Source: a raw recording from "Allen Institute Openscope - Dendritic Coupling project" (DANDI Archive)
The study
The collection was made to test predictive coding ideas, asking whether coupling between apical dendrites and cell bodies of pyramidal neurons depends on how well visual input matches predictions. Mice were habituated to Gabor sequences and natural movies, whose patterns were violated in later sessions.

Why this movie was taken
It is one excerpt of many, not chosen for its content. Awake head-fixed female mouse 621602 (Rbp4-Cre;Camk2a-tTA;Ai93, 168 days old), primary visual cortex, GCaMP6f in layer 5 pyramidal neurons (brighter when calcium rises). Two planes were recorded simultaneously by two-photon: left, nominal 19 µm, aimed at apical dendrites; right, nominal 349 µm, aimed at cell bodies. Bright cells can ghost at the same spot in the other panel. Movies: 'flower' reversed 0.8-9.8 s, 'flower' forward 10.8-19.8 s, 'Touch of Evil' reversed 20.8-29.8 s, 'flower' reversed then forward 30.8-39.8 s, 'Touch of Evil' forward then reversed from 40.8 s; 1 s blanks between. The mouse runs throughout (2.1 s means 21-60 cm/s). 160 frames, 0-42.55 s; three raw frames (11.2 Hz) averaged per frame, about 0.27 s each. Motion-corrected and denoised by the authors; fixed contrast set separately per panel, so brightness is not comparable between them. Scale not recorded; orientation may be rotated or mirrored.

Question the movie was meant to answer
When and where does calcium signal change in each plane, and does it relate between planes, to the movies or to running?

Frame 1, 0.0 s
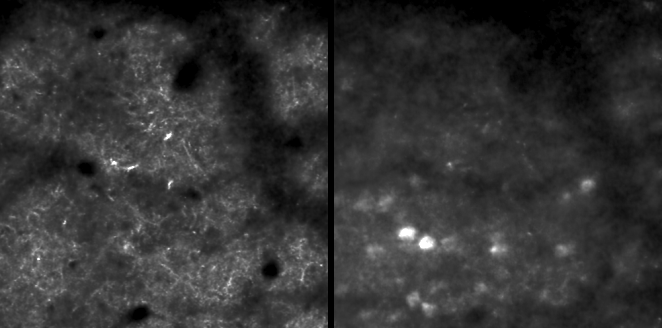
Layer 5 pyramidal neurons are filmed at both ends: their somata lie deep in visual cortex, while their apical dendrites climb to layer 1 and branch into tufts just under the pia. In other work, the soma integrates mostly feedforward and local input near the axon, whereas the tuft receives much of the feedback from higher areas, and strong tuft input can trigger dendritic calcium spikes that promote burst firing. GCaMP6f reports calcium from spikes, backpropagating action potentials and local dendritic events, outlasting each by hundreds of milliseconds. The experiment asks whether soma and tuft calcium stay coupled when familiar movies are reversed.

The animal is running and the first movie has not begun, so this is ongoing activity. Two neighbouring somata are strongly loaded with calcium, several others moderately, and most are faint, though uneven expression could contribute. The superficial plane holds a dense mesh of fine tuft branches, interrupted by unlabelled, probably vascular, gaps; only a few short segments shine. In this cell type tuft events usually spread through the whole tuft and single-branch events are rare [PMC6974354], so each segment is probably where an active tuft crosses the imaged plane. One small spot among the somata matches such a segment's position and is probably its ghost. A single frame cannot separate an active cell from one that is constantly bright, nor assign branches to somata.

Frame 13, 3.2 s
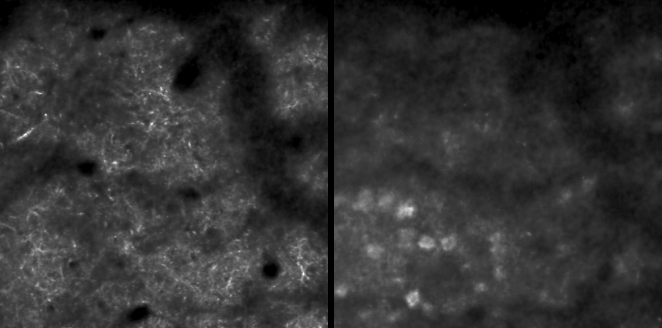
Layer 5 becomes strongly active in both planes as the reversed flower movie begins at 0.8 s, although some cells started earlier. The tuft branches lit at 0.0 s dim by 0.5 s and relight at 0.8-1.1 s, while two somata and a narrow, process-like profile rise steeply, and by 1.3 s about ten somata are loaded together. A cell beside the loaded pair and two distant cells were already brightening in the blank, so the movie cannot have started those. The steep rises allow an onset response, but one trial cannot show it.

The surge fades by about 2 s and firing becomes staggered. The two cells loaded at the start were active, not constantly bright: one loses most of its excess calcium by 0.5 s, the other by about 2 s. Two further somata rise steeply from 2.9 s and are high at 3.2 s. Fast rises and slower declines fit spike bursts followed by calcium clearance and GCaMP6f unbinding.

The tufts go quiet by 1.6 s; a cluster of segments then lights at 2.1-2.7 s, followed by a long branch elsewhere at 3.2 s. The cluster could be one neuron's tuft or several neurons' branches. It peaks while most somata are fading, but their parent cells may lie outside the deep plane, so this does not show uncoupling.

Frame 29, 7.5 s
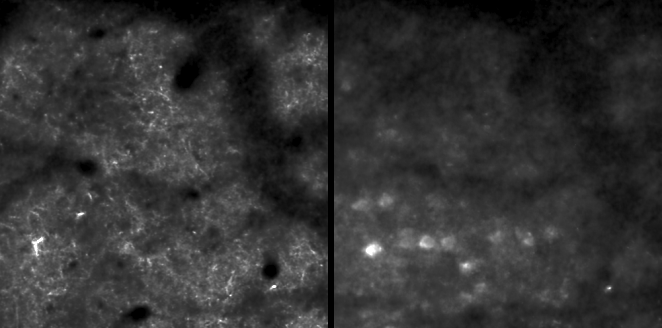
Layer 5 neurons keep firing in short, staggered episodes through the reversed flower movie. The two somata raised at 3.2 s fade within about a second. Two neighbours, the cell that dimmed first at the start and the one beside it, then surge together, peaking at 5.1-5.4 s and losing more than half of that signal by about 6.4 s. Shared visual input could drive them, though one coincidence cannot show this. By 7.5 s another soma is strongly loaded, having begun to brighten at 6.7 s.

One forked tuft branch lights at 4.5 s and again at 7.5 s, with a nearby curved segment active between. A soma offset from it laterally rises at the same two times and is dim between, so they could belong to one neuron, but two matches are weak evidence. The strongest soma at 7.5 s lies at the fork's own position. Ghosting can add little to its signal, because the equally bright fork left almost no deep signal at 4.5 s, and the soma began to rise before the fork relit. No population-wide surge accompanies the continuous running.

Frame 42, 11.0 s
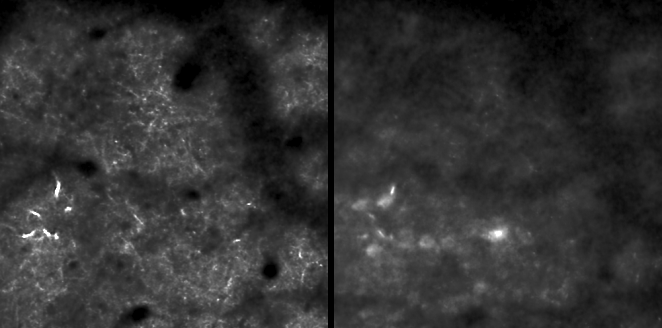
Layer 5 becomes active in both planes together at about 7.8-8.6 s, then somatic and tuft calcium peak at different times across the change of movie. Several somata fire within a second while separate tuft branches flare: the cell offset from the fork, as the fork itself is bright, a more distant one, and one of the earlier pair, which peaks last. The tufts then fall quiet. The soma beneath the forked branch dips at 8.3-8.6 s as the fork dims, then rises again at 8.8-9.4 s with the fork dark, so it fires a second time and its signal is real somatic calcium, not ghosting.

Two neighbouring somata surge from 9.4 s, peak as the reversed flower movie ends, and fade during the blank; the tuft plane is almost dark at their peak. Their rise precedes the movie's end, so it is not an offset response. At 11.0 s, 0.2 s into the forward movie, a cluster of tuft segments lights, perhaps one neuron's tuft, and a distant soma brightens. That soma and one tuft branch had begun rising in the blank, which weakens an onset explanation. The thin streaks among the somata match the tuft cluster and are probably its ghosts, not dendrites of those cells.

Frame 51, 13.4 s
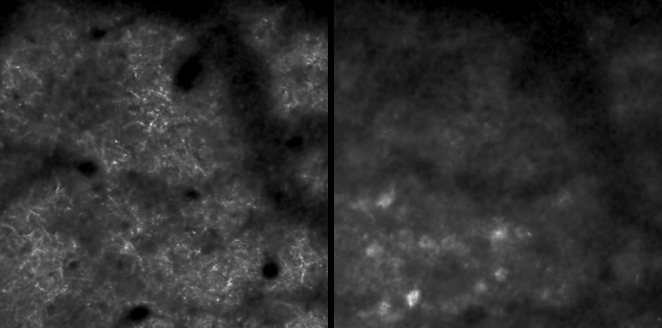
Layer 5 activity keeps passing between small groups early in the forward flower movie, and tuft events here end sooner than somatic ones. The tuft cluster stays loaded through 11.2 s, when scattered short segments elsewhere join it, and has mostly cleared by 11.8 s. The distant soma peaks about 0.3 s after the cluster, is still bright at 11.8 s and falls by 12.3 s. Calcium transients are slower in layer 5 somata than in their dendrites [PMC6974354], so the lag is compatible with one neuron but does not show it. The streaks among the somata vanish with the cluster, supporting the ghost reading.

Somata then take turns: the distant soma's neighbour by 12.3 s, another across the group at about 12.6 s, and three more by 13.4 s. The neighbour's ring shape fits GCaMP6f excluded from the nucleus. Only one tuft branch at 11.8 s and a remote patch at 12.6-12.8 s light meanwhile.

The strongest soma at 13.4 s and a smaller companion are cells that also fired at 3.2-3.5 s. Both times they rise a little over 2 s into a movie, once reversed and once forward, so they may follow the time since onset, though two repeats could be chance.

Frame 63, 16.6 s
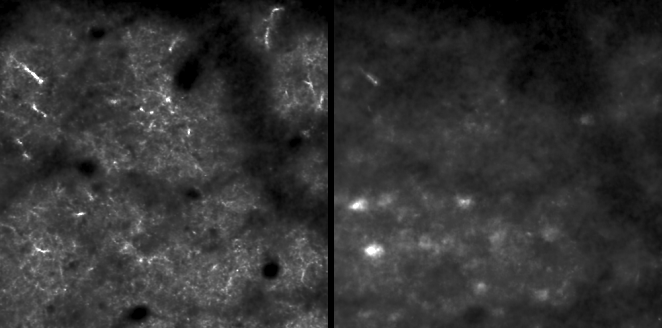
Layer 5 passes through a lull and then becomes active in both planes almost together. The three somata raised at 13.1-13.4 s decay by 14.5 s, and until 15.5 s the tufts show only brief, isolated events, such as one short segment at 15.0 s. One soma at the group's far edge brightens at 15.8 s and the leftmost soma by 16.1 s, while the tufts are still mostly dim. By 16.6 s the first is already fading, the leftmost is strong, another soma is heavily loaded, a third flares, and many separate tuft branches shine on both sides of the unlabelled gap.

Tuft calcium is as widespread here as at any time so far, yet fewer somata join than at 1.1 s or 8 s. The scattered branches probably belong to several neurons, many with somata outside the deep plane. Shared visual content, feedback or arousal could recruit them; it comes nearly 6 s into the forward flower movie, so it is not an onset response. The early soma need not own any lit branch. The deep streak is probably a branch ghost, and a segment overlying the strongest soma may add slightly to its signal.

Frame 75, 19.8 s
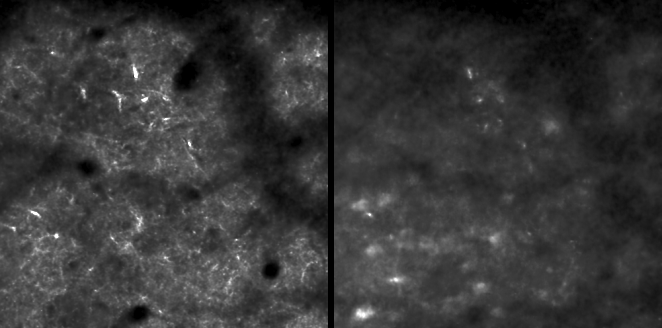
The shared surge dissolves within about a second, and after a quiet stretch both planes become active together again as the forward flower movie ends. By 17.1 s different tuft branches light and a soma across the group flares, but tufts are nearly silent by 17.7 s. The strongest soma dims more slowly and stays above its neighbours to 19.3 s, probably through slower clearance or continued firing. One soma peaks at 18.5-18.7 s as a few tuft segments fade, and the leftmost soma partly relights at 19.3 s while tufts are quiet.

By 19.8 s a compact group of tuft branches shines, perhaps mainly one neuron's tuft. A soma at the group's margin, another set apart and a narrow cell profile brighten without overlying tuft segments, so these signals are probably real; the matching fine specks are ghosts. At the reversed movie's end somata surged over dark tufts, so the endings share no fixed pattern. The margin soma and the narrow profile were already half-way up by 19.5 s, so the movie's end did not start them; for the tuft group and the soma set apart the timing is too close to separate late-movie drive from an offset response.

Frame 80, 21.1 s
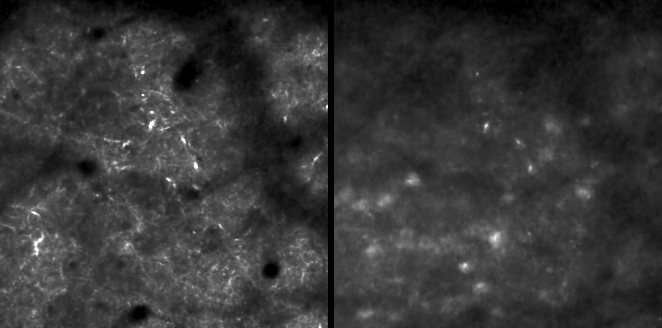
Layer 5 tuft calcium peaks just after the forward flower movie ends, dwindles through the rest of the blank, then returns in both planes within about 0.3 s of the reversed "Touch of Evil" starting at 20.8 s. The first tuft group fades by 20.3 s while other branches nearby light, so calcium passes to different branches rather than persisting in one set. The narrow profile and the margin soma fade over the same period; the soma set apart peaks at 20.1-20.3 s, and another rises within the blank to peak at 20.6-20.9 s.

At 21.1 s three separated somata brighten, one faintly visible by 20.9 s, while tuft branches light in several places. One of them is the forked branch of 4.5 and 7.5 s, and the soma offset from it rises with it for the third time, so these two probably belong to one neuron. The three somata have no bright overlying branch; the sharp specks farther up match tuft segments and are ghosts. Some tuft calcium has appeared within 0.3 s of each movie's start, compatible with onset drive or feedback. Similar events also occur mid-movie and in blanks, however, so chance remains possible.

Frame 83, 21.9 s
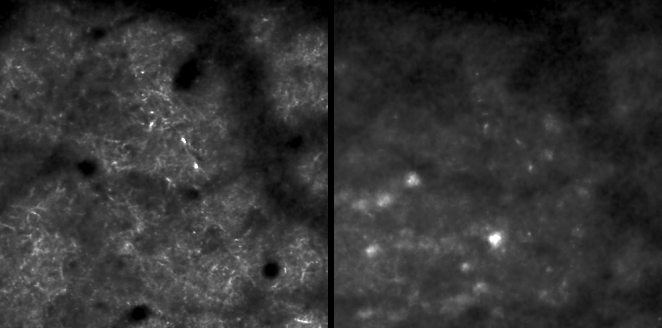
Layer 5 activity at the start of reversed "Touch of Evil" peaks in both planes at 21.4 s, then outlasts itself in a few somata while most tuft calcium clears. The most strongly loaded soma rises steeply by 21.4 s and is still high at 21.9 s. It overlaps the distant soma of 11.2 s in position but has its own footprint, so it is probably a separate, adjacent cell. A second soma farther off also rises by 21.4 s and holds. The soma paired with the forked branch fades from 21.7 s and another separate soma is already declining by 21.4 s, so cells responding within the same second differ in duration. Sustained firing probably keeps the strongest cell loaded, though slow clearance after one burst could contribute.

The tuft branches stay lit through 21.4 s, then the fork drops sharply by 21.7 s, just before its soma, and most others dim by 21.9 s, and their ghosts among the somata weaken with them. A remote tuft branch lights at 21.9 s without a matching somatic rise. Tufts again clear faster than somata even in a probable pair, so this lag reflects kinetics and cannot show uncoupling.

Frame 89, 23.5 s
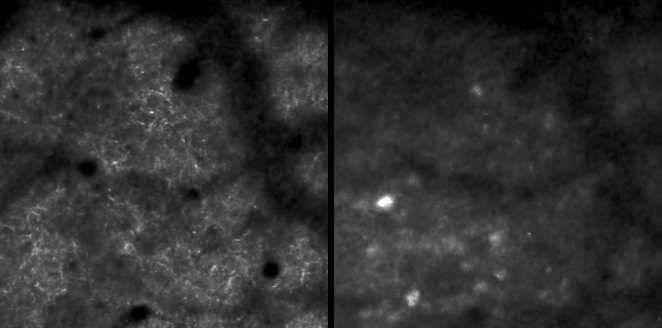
A new set of layer 5 neurons takes over from the early-movie group while the superficial tufts go quiet. The strongest soma from 21.9 s declines steadily to a modest level by about 22.7 s, as expected if its firing stopped and calcium was cleared; the other early somata fade more gradually or had already weakened. The remote tuft branch is nearly gone by 22.5 s, along with most remaining lit segments.

A soma that had stayed partly loaded then rises steeply at 23.0 s and is strongest by 23.3-23.5 s. A second rises with it, and a distant third joins at 23.3 s. No matching bright tuft branches appear, so these signals are not ghosts. In other work about 40% of layer 5 somatic events fade before reaching the distal tuft [PMC6974354], so somatic firing without tuft calcium is plausible here. Equally, these cells' tufts may lie outside the superficial plane.

The second soma is the cell that fired at 3.2-3.5 and 13.4 s, and its small companion joins again. It has now risen a little over 2 s into three movies with different content or direction. That favours something tied to time since onset, or a repeating behaviour such as eye movement, over any one scene; steady running does not explain it.

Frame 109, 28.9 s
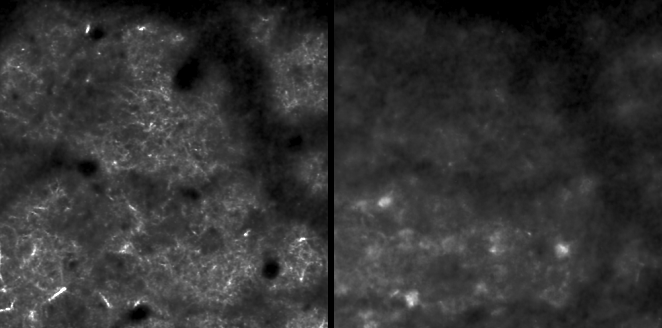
Layer 5 passes through about four seconds of sparse activity, with one neuron as the exception, before both planes become active again late in reversed "Touch of Evil". The strongest soma stays loaded to 28.1 s but rises in separate bouts, dipping near 25.4 s and again near 27.3 s and recovering each time, then weakens by 28.9 s. The soma that rose with it is near baseline by 25.4 s, so repeated firing, rather than slow clearance, maintains the strong cell's calcium. The tufts show only isolated segments meanwhile.

By 28.1 s the faded soma fires again, this time late in the movie, so its firing is not confined to the third second. A small profile in the central group brightens, and a few tuft branches light. By 28.9 s many separate branches shine, probably from several neurons, and a distant soma surges without an overlying branch. The streak beside the re-firing soma is a branch ghost. This shared rise precedes the movie's end, excluding an offset response; visual drive or feedback could recruit it. The running animal's quiet stretch shows running alone is insufficient.

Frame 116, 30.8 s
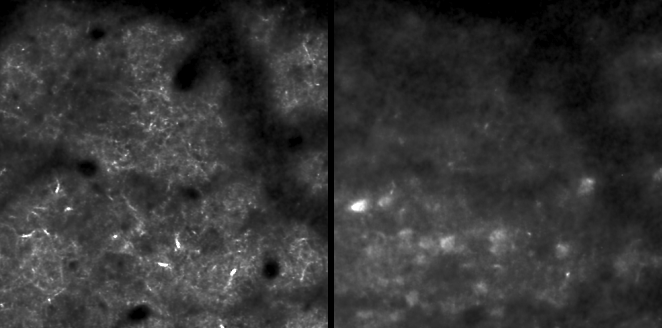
Layer 5 activity wanes in both planes around the end of reversed "Touch of Evil", then re-emerges as the next flower movie begins. The late-movie tuft branches are fading by 29.2 s. Branches elsewhere light at 29.4-30.0 s, across the movie's end, and the tufts are quiet only from about 30.2 s, while the somata active at 28.9 s dim more slowly. A soma at the group's margin, faintly rising by 29.4 s, peaks at 30.0-30.2 s; that early start argues against a pure offset response.

At 30.8 s the leftmost soma surges steeply, a central soma strengthens and several separate tuft branches light. Neither soma has an overlying branch large enough to explain its signal, but the streak above the leftmost soma's neighbour and a lower speck are branch ghosts. Both somata were slightly raised by 30.5 s, so activity was building in the blank. The margin soma and the central soma are cells that also brightened from the blank into the first reversed-flower movie at 0.8 s, so their firing may be tied to this point in the sequence. The leftmost soma's surge coincides with movie onset but may be too early to be driven by it, and a spontaneous burst remains possible.

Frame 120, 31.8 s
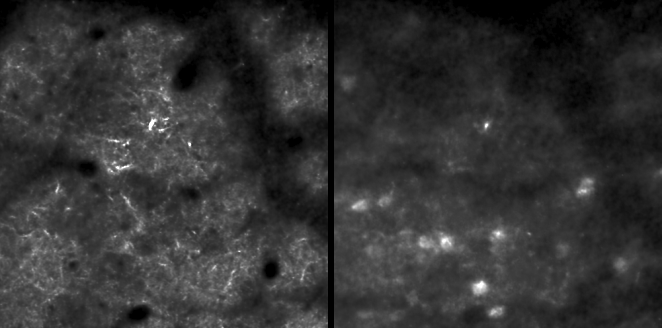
Layer 5 becomes broadly active in the first second of the reversed flower segment, with different cells peaking in turn. The leftmost soma is still near peak at 31.0 s, then declines steadily, as expected if its burst ended and calcium is being cleared. The first tuft branches fade from 31.3 s, taking the ghost streak beside its neighbour with them. They are the cluster of 11.0 s, and the central-group soma that rises sharply by 31.0 s is the distant soma of 11.2 s, so this soma and cluster probably belong to one neuron.

The margin soma and a distant one peak near 31.3 s. A central pair strengthens by 31.6 s, and two somata at the group's lower edge surge at 31.8 s; none has an overlying branch bright enough to explain its signal. A separate tuft territory lights from 31.0 s and builds to 31.6-31.8 s; the sharp speck above the somata is its ghost.

The margin soma, the distant one and one of the central pair also peaked in the first second or so of the first reversed flower movie. Their return at the same phase supports movie-linked firing, by shared scenes or by onset itself, although some had started in the blank.

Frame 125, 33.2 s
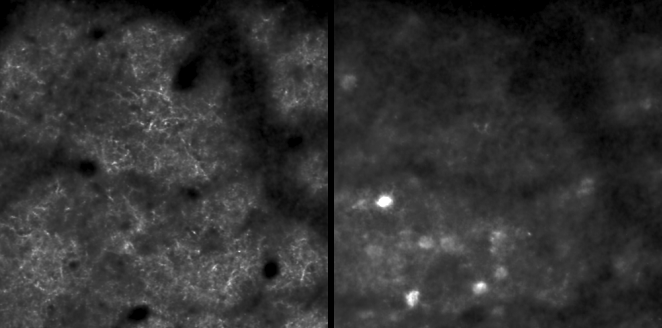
Layer 5 activity passes to a new set of neurons while the superficial tufts fall quiet. The tuft territory lit at 31.8 s weakens steadily and has mostly cleared by 32.4-32.6 s, and its ghost speck fades with it. The stronger lower-edge soma keeps loading until 32.1-32.4 s and then declines slowly, whereas its partner and the central pair fade sooner, so burst strength or duration probably differs among these cells.

The leftmost soma's neighbour then rises by 32.9 s and surges by 33.2 s, together with another lower-edge soma; a smaller cell joins weakly. None has a bright overlying branch. The thin process beside the surging soma does not clearly brighten with it, favouring a tuft ghost over its own dendrite.

The lower-edge soma and the smaller cell are those that fired at 3.2-3.5, 13.4 and 23.3 s, now a fourth time a little over 2 s into a movie; the leftmost soma's neighbour joined them at 23.3 s too. The movies differed in content or direction, so time since onset, or behaviour repeating with it, explains this better than one scene. As before, no tuft branch lights with them, so either their spikes do not load the tuft or their tufts lie outside the plane.

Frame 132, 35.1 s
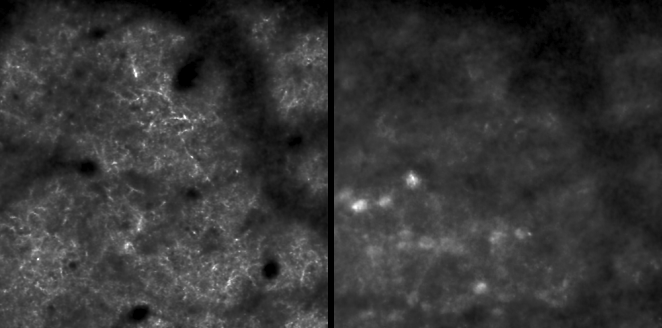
Layer 5 neurons hand activity to another small group, and tuft calcium returns only at the end. The strongest soma falls steadily to a modest level by 34.3-34.5 s, as expected once its burst stopped, while one lower-edge soma and the smaller cell are near baseline by 34.3 s. The other lower-edge soma stays partly loaded to 35.1 s, so it probably keeps firing, though slow clearance could contribute.

A soma at the group's far side brightens by 34.3 s, peaks around 34.5-34.8 s and is fading by 35.1 s; the sharp speck at its edge was already present and is probably a ghost. Above the group a soma rises from 34.8 s, and the leftmost soma relights at 35.1 s, when at least two separate tuft branches light. Neither soma underlies a bright branch. If the movie switches to forward halfway, near 35.3 s, these rises precede the switch and cannot be responses to it; late reversed-movie content or spontaneous firing remains possible.

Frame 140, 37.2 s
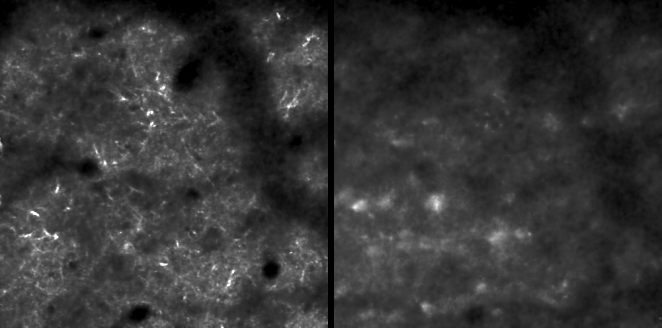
Layer 5 shows no population-wide surge at the probable switch to forward play near 35.3 s, then many tuft branches become active while only a few somata rise. The leftmost soma and a tuft branch across the field peak at 35.3 s, but both were already active at 35.1 s, so the switch did not start them. The soma above the group is almost dark by 35.9 s. The far-side soma that fired around 34.5 s fires again, peaking at 36.1-36.4 s with no bright overlying branch; this rise allows a response to the switch but does not show one.

A tuft group lights by 36.4 s, and by 36.9 s separate branches shine on both sides of the unlabelled gap, probably from several neurons. A central soma is only moderate then and strong by 37.2 s, with a lower soma brightening too. Widespread tuft calcium before that somatic peak could reflect feedback, but parentage is unknown. The distant diffuse deep signal lies beneath lit branches and is probably a ghost.

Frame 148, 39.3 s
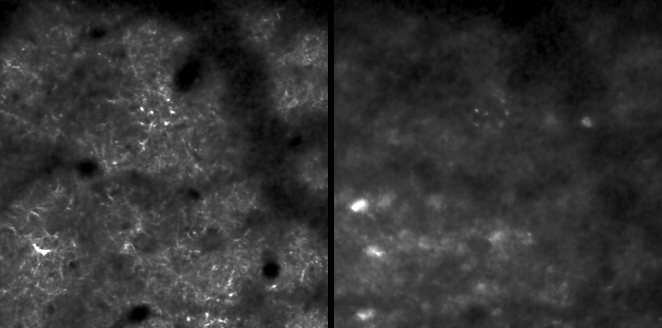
Layer 5 lets the broad tuft event lapse quickly while somata clear more slowly, then a new group fires before the forward segment ends. One branch group strengthens at 37.5 s, but most tuft calcium is gone by 38.0 s and the tufts are nearly quiet by 38.3-38.5 s. The central soma fades after 37.5 s; a lower soma peaks at 37.5-37.7 s and stays loaded at 38.0 s, again outlasting the tufts. This branch group and lower soma are the cluster and cell that rose together at 11.0 and 31.0 s, so a third match strengthens the case that they are one neuron.

The leftmost soma, moderately loaded throughout, then surges by 39.3 s, so it probably kept firing before a stronger burst. A lower-edge soma and a small distant one also rise by 39.1 s. None of these lies under a bright branch, so their signals are probably real. Another apparent somatic rise lies beneath a newly bright curved branch and shares part of its elongated shape. Ghosting contributes, but the same branch, equally bright at 5.4 s, left almost no deep signal, so some of this is probably real calcium below it. The dotted cluster farther off is a ghost of tuft segments.

These rises precede the movie's end near 39.8 s, excluding an offset response.

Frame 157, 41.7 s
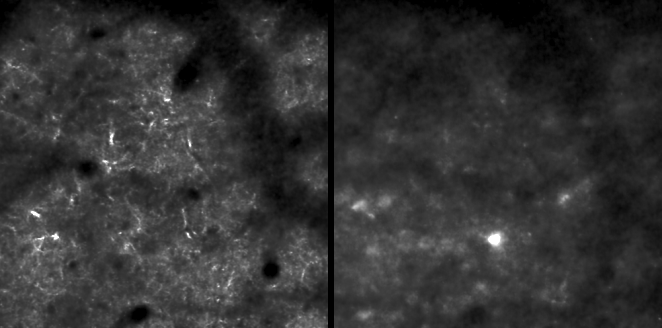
Layer 5 quietens in the blank, then one central neuron fires strongly around the start of forward "Touch of Evil". By 40.1 s most tuft calcium has fallen, the small distant soma has weakened, and the curved branch fades together with the deep signal beneath it. A different branch lights at the same place by 40.7-40.9 s with no deep signal below it, so ghosting alone does not explain the earlier rise.

The central soma, almost dark at 40.1 s, is rising by 40.4 s, heavily loaded by 40.7 s and stays so to 41.7 s, probably through sustained firing. With onset at 40.8 s, its rise began in the blank and is too early for visual drive. It is the cell that fired as reversed "Touch of Evil" began at 21.1 s, while its overlapping neighbour, active at 11.2, 31.0 and 37.5 s in flower movies, stays silent. The leftmost soma partly recovers by 40.7 s, then fades by 41.7 s while the streak beside it brightens with a tuft segment at the same position, so that streak is a ghost, not its dendrite.

A long tuft branch lights at 40.9-41.2 s, then other branches by 41.7 s. A distant soma, rising from 41.2 s without an overlying bright branch, could be visually driven. Running continues throughout, so it explains none of this timing by itself.

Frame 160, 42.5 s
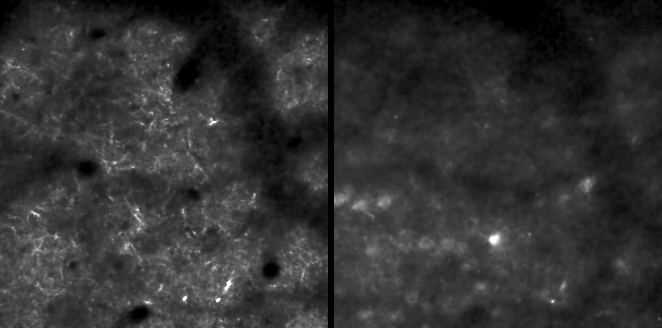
Layer 5 activity passes to new tuft branches and other somata in the second second of forward "Touch of Evil", while the central neuron's calcium slowly falls. That soma is still the strongest at 42.5 s, so its firing has probably weakened rather than stopped outright, though slow clearance could contribute.

The distant soma fades by 42.0 s as its close neighbour brightens and holds; neither lies under a branch bright enough to explain it. Following movie content is plausible for such staggered neighbours, but one pass cannot show it. The leftmost soma keeps fading, while a cell at the field's edge beside it rises to its strongest at 42.3 s.

Several tuft branches lit at 41.7 s dim by 42.0-42.3 s. One oblique branch peaks at 42.3 s, while a separate lower group lights then and persists; the sharp deep specks beneath that group are its ghosts.

Across the excerpt, activity in the two planes rises and falls together more than chance, most strongly just after movies begin, and tuft calcium clears sooner. Two somata repeatedly fire with their own set of branches and are probably joined to them, whereas others fire with none. Few repeats leave any link to prediction unresolved.

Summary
Layer 5 pyramidal neurons combine input arriving near their somata with input to their layer 1 tufts; GCaMP6f reports the resulting calcium at both depths. Throughout the run, small groups of neurons fired in turn over a mostly faint population. The three largest somatic surges came just after movies began, at 1.1, 21.4 and 31.0 s, each with tuft calcium, though some cells had started in the blank. Both planes were also active together near 8, 16.6, 19.8 and 28.9 s. Some cells recurred: one lower-edge soma and a small companion rose a little over 2 s into each of the four movies that ran that long (3.2, 13.4, 23.3, 33.2 s), always over tufts without a matching branch. Another soma stayed loaded from 23.0 to 28.1 s in three bouts. Two overlapping cells took different movies: one fired at 11.2, 31.0 and 37.5 s in flower movies, the other at 21.4 s and from 40.4 s, around "Touch of Evil". Tuft segments typically lost half their signal in about 0.5 s and somata in about 0.8 s, as expected from slower somatic kinetics [PMC6974354].

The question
Largely answered for when and where, partly for the rest. Calcium changes as sparse, staggered somatic episodes deep and short branch events superficially. The amount of activity in the two planes is correlated (about 0.46, without lag, above any time-shifted control), and two somata repeatedly fired with their own branches: one with a forked branch at 4.5, 7.5 and 21.1 s, one with a branch cluster at 11.0, 31.0 and 37.5 s. Other somata fired over dark tufts (9.9, 23.5, 33.2 s), which fits reports that about 40% of somatic events fade before the distal tuft [PMC6974354], or tufts outside the plane. Ghosts, such as the deep streak at 16.6 s, add false matches but are usually weak. Activity relates to the movies: in the second after onset somatic activity was about twice that expected from time-shifted controls, and several cells returned at the same phase of both reversed-flower starts. Movie ends had no such effect. Neither plane clearly followed running speed averaged over 2.1 s, and the animal never rested, so running itself is untested. Single or few presentations leave prediction unresolved.

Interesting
First, one soma and its companion fired a little over 2 s after all four onsets despite different content or direction. This could be a response locked to time since onset, or to a regular eye movement or arousal change. I am fairly confident of the recurrence, less so of its cause, because the soma also fired at 28 s. Randomised blank lengths with eye tracking would test it.

Second, some cells brightened in the blank shortly before a movie began (0.5, 30.5 and 40.4 s). Anticipation of a regular sequence is possible, but spontaneous firing is at least as likely; confidence is low. Omitting an expected movie would separate them.

Third, two soma and branch pairs are probably single neurons, each matched on three separate events with no strong mismatch. Tracing the trunk between planes, or stimulating the soma and watching the branch, would confirm it, and would let coupling be compared between expected and reversed movies in identified cells.

